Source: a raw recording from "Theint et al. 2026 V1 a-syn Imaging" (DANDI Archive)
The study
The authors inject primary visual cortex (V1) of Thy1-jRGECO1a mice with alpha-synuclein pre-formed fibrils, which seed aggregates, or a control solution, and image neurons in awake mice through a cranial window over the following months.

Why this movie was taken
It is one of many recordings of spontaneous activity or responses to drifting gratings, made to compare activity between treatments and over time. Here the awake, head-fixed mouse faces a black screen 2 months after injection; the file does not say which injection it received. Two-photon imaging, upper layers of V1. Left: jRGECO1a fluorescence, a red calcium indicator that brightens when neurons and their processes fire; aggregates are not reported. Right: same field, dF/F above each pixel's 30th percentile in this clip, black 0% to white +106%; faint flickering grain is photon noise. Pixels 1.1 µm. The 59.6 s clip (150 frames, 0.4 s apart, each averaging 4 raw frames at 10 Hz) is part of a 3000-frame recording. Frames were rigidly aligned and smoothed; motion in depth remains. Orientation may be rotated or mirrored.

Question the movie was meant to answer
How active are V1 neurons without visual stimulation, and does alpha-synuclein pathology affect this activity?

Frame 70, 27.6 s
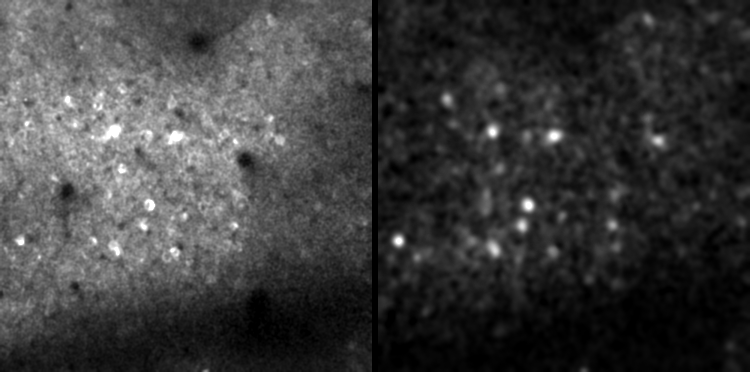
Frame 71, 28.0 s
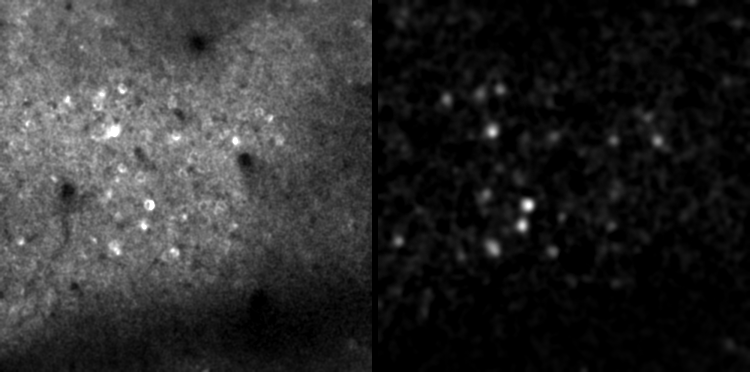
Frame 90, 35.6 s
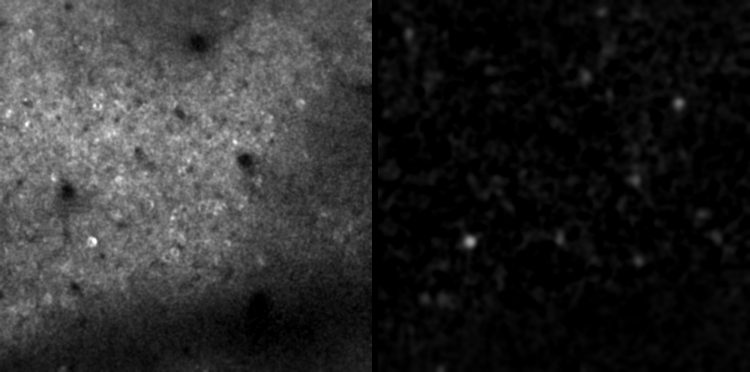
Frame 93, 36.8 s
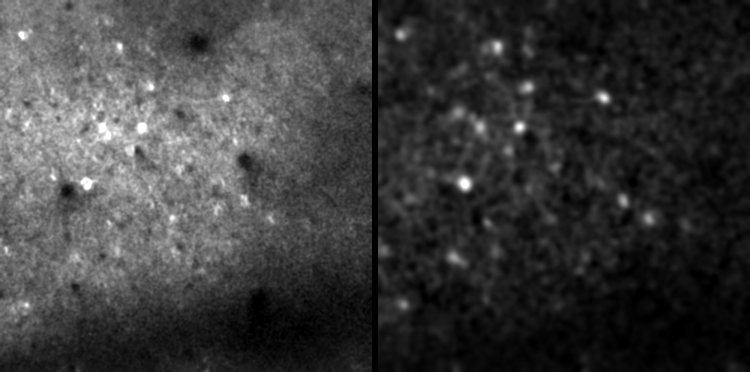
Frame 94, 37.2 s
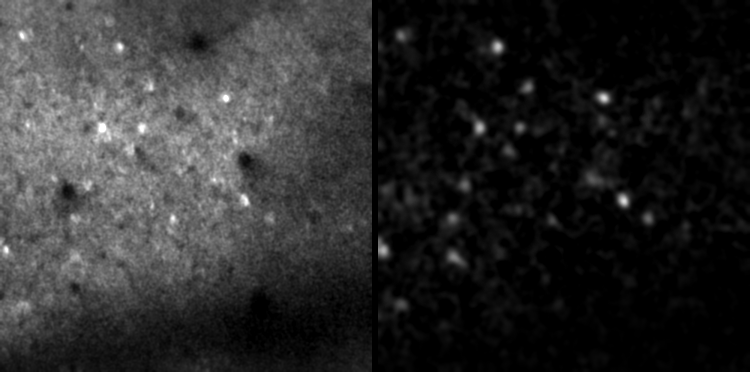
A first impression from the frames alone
The 27.6 and 49.2 s events share about five active positions, with the order of strength in the close pair reversed. Frames: the notes credit two returning strong cells. In the close-ups, five positions coincide: a row cell, both members of the close pair, the central cell (weak at 27.6 s, strong at 49.2 s) and the soma toward the shadow. At 27.6 s the pair member nearer the row is brighter; at 49.2 s its partner is much brighter. Other strong cells belong to only one event. Inference: part of an ensemble may return with different gain per cell, rather than being replayed as a fixed pattern. Similar focus at both times would favour seeing the same cells, but would not by itself make them active together.

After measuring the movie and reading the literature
Two bursts share cells, not clearly beyond chance
Two bursts of spontaneous activity 22 seconds apart in a mouse's visual cortex share five bright cells, and two neighbours change from nearly equal to clearly unequal, but the total overlap is not clearly more than the cells' own activity rates would give.

The decisive tests come first. Many blind-chosen events in the 3000-frame recording could not be examined, because only 60 s was available. The same cells could not be found in the mouse's two other recordings. The test that could be run, overlap against each cell's own activity, did not reach significance.

In this awake mouse facing a black screen, V1 neurons brighten together at 27.6 s and again at 49.2 s. All five positions named by the first reader are active both times, above five noise SD, at stable positions where centroids were compared. The reversed order in the close pair is less secure. At 49.2 s the partner is clearly brighter by every measure. At 27.6 s the two are nearly equal: the cell nearer the row leads in the aperture mean and at the clipped dF/F peak, but not in a Gaussian-weighted measure (0.54 against 0.58, noise 0.047). What is seen, then, is a ratio falling from about one to about one half.

Focus does not make these cells appear: masked surrounding texture is as similar across the events as usual at that interval. A small depth change could still contribute to the first cell's fall, because more of its ring is lit in the first event. Frame averaging cannot create the shared positions.

Two of the five say little. The central cell is above threshold in 43% of frames, and the soma near the shadow fires 17 times. Across 202 positions the events share 13, where rates predict about nine (p 0.12-0.13; 0.075 with a stricter shuffle); without close duplicates, 11 of 183 against 7.6 (p 0.127). These events rank 8 of 47 event pairs in the clip. Against this reading, the excess is present at every threshold, one central-region choice reaches p 0.043, and the named five do beat circular shifts, although they were chosen for coinciding.

Order changes between strong cells occur in 96 of 263 pairs here and 35 of 114 in other movies, but clear ones are uncommon: 30 of 263 and 3 of 114. I therefore do not claim that clear swaps are ordinary.

Conclusion: shared positions confirmed, full reversal uncertain, returning ensemble not supported by 2 events in 1 movie, though a modest effect is not excluded. V1 ensembles with core and rotating members are known (PMC8376248). Only one pair's strength change is left, with its cause untested. The source paper could not be opened, and nothing here bears on alpha-synuclein, since the injection is not stated.

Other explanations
1. A real, partly recurring ensemble with a different gain per cell: about 20%. For: the small consistent excess above, and rare cell A joining both times. Against: not significant, cells picked afterwards, 7 of 47 event pairs overlap more relative to chance.

2. Focus alone makes the cells appear: about 2%. Against: texture with active cells masked correlates 0.77-0.79 across the events, equal to the median at that lag (0.77); local shifts <=0.4 px; block means correlate 0.95-0.97; A and B are dark in other frames of the same texture. For a slower change: slow components of the texture do differ between events (PC1 0.02 against 0.14).

3. Depth or partial-volume change contributes to A's drop: about 20% as a contributor, not exclusive. A is a full ring at f70-71, mostly its right side at f124-125; but the same crescent appears at f72-74 as A fades.

4. Display clipping: A is clipped most at event 1 and B at event 2. It shrinks the differences and leaves the event-1 order uncertain in the left panel.

5. Calcium carry-over or raised baseline: B sat 0.15-0.25 up before event 2. It explains part of B's level, not A's fall.

6. Averaging, alignment or excerpting: averaging 4 raw frames cannot create shared positions. It can alter one-frame peaks by timing, but each rise spans two frames and event sums also change (A 1.23 to 0.79, B 1.33 to 2.04). The 60 s excerpt makes rates uncertain and non-stationary (C), and there is only this one pair of events to judge.

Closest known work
Nearest: PMC8376248 (Long-term stability of cortical ensembles, eLife 2021), passages opened. Same: awake mouse V1 layer 2/3, spontaneous two-photon activity, ensembles with a retained core and rotating members, Jaccard similarity and shuffles. Differs: GCaMP, longer sessions, weeks of tracking, binary membership in the passages read. It groups frames within a session at Jaccard >2/3 and calls ensembles stable across days at >=1/3; these two events reach 0.19-0.26, with different processing, so the comparison is loose. Left as new: only the strength change within one pair of cells, whose cause is untested.

PMC4492006 (neuronal avalanches, awake rat layer 2/3, eLife 2015), passages opened. Same: highly variable spontaneous clusters in pyramidal neurons. Differs: rat; no pairwise strength order in the passages seen.

PMC8643497 (alpha-synuclein seeding, mouse somatosensory cortex), passages opened. Same: fibril seeding, awake two-photon imaging; stationary pairwise correlations did not differ between groups. Differs: area, striatal injection, 9 months; no event-to-event membership in the passages seen.

PMC11015011: search opening only.

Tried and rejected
- First ROI detection used a per-pixel MAD, inflated in very active cells; it missed C and S and gave 10 against 5.55 (p 0.045-0.049). Replaced by local difference noise, which finds all five.
- My earlier statement that swaps of strength are common was too broad. The 36% (this movie) and 37-46% (four others) of a check include near-ties and weak cells. Among cells above 8 SD in both events, 96 of 263 pairs reverse here, but only 30 of 263 do so with both differences >=2 SD, and 3 of 114 in the other movies. Within these two events 9 of 28 strong pairs reverse, 2 of 28 clearly. By that measure A/B is not a reversal.
- Circular-shift p values for the named five: small, but post hoc, and the shift destroys population synchrony.
- Co-firing triples exceed shifts (22,142 against 11,712-14,207): general synchrony, not this ensemble.
- Mean event-pair z near zero is partly forced, since rates come from the same clip. The same measure two frames later gives mean z 2.1-3.7, so it can detect persistence.
- Cell matching in this mouse's other recordings failed.
- The grating movie was not opened: another mouse, driven activity.

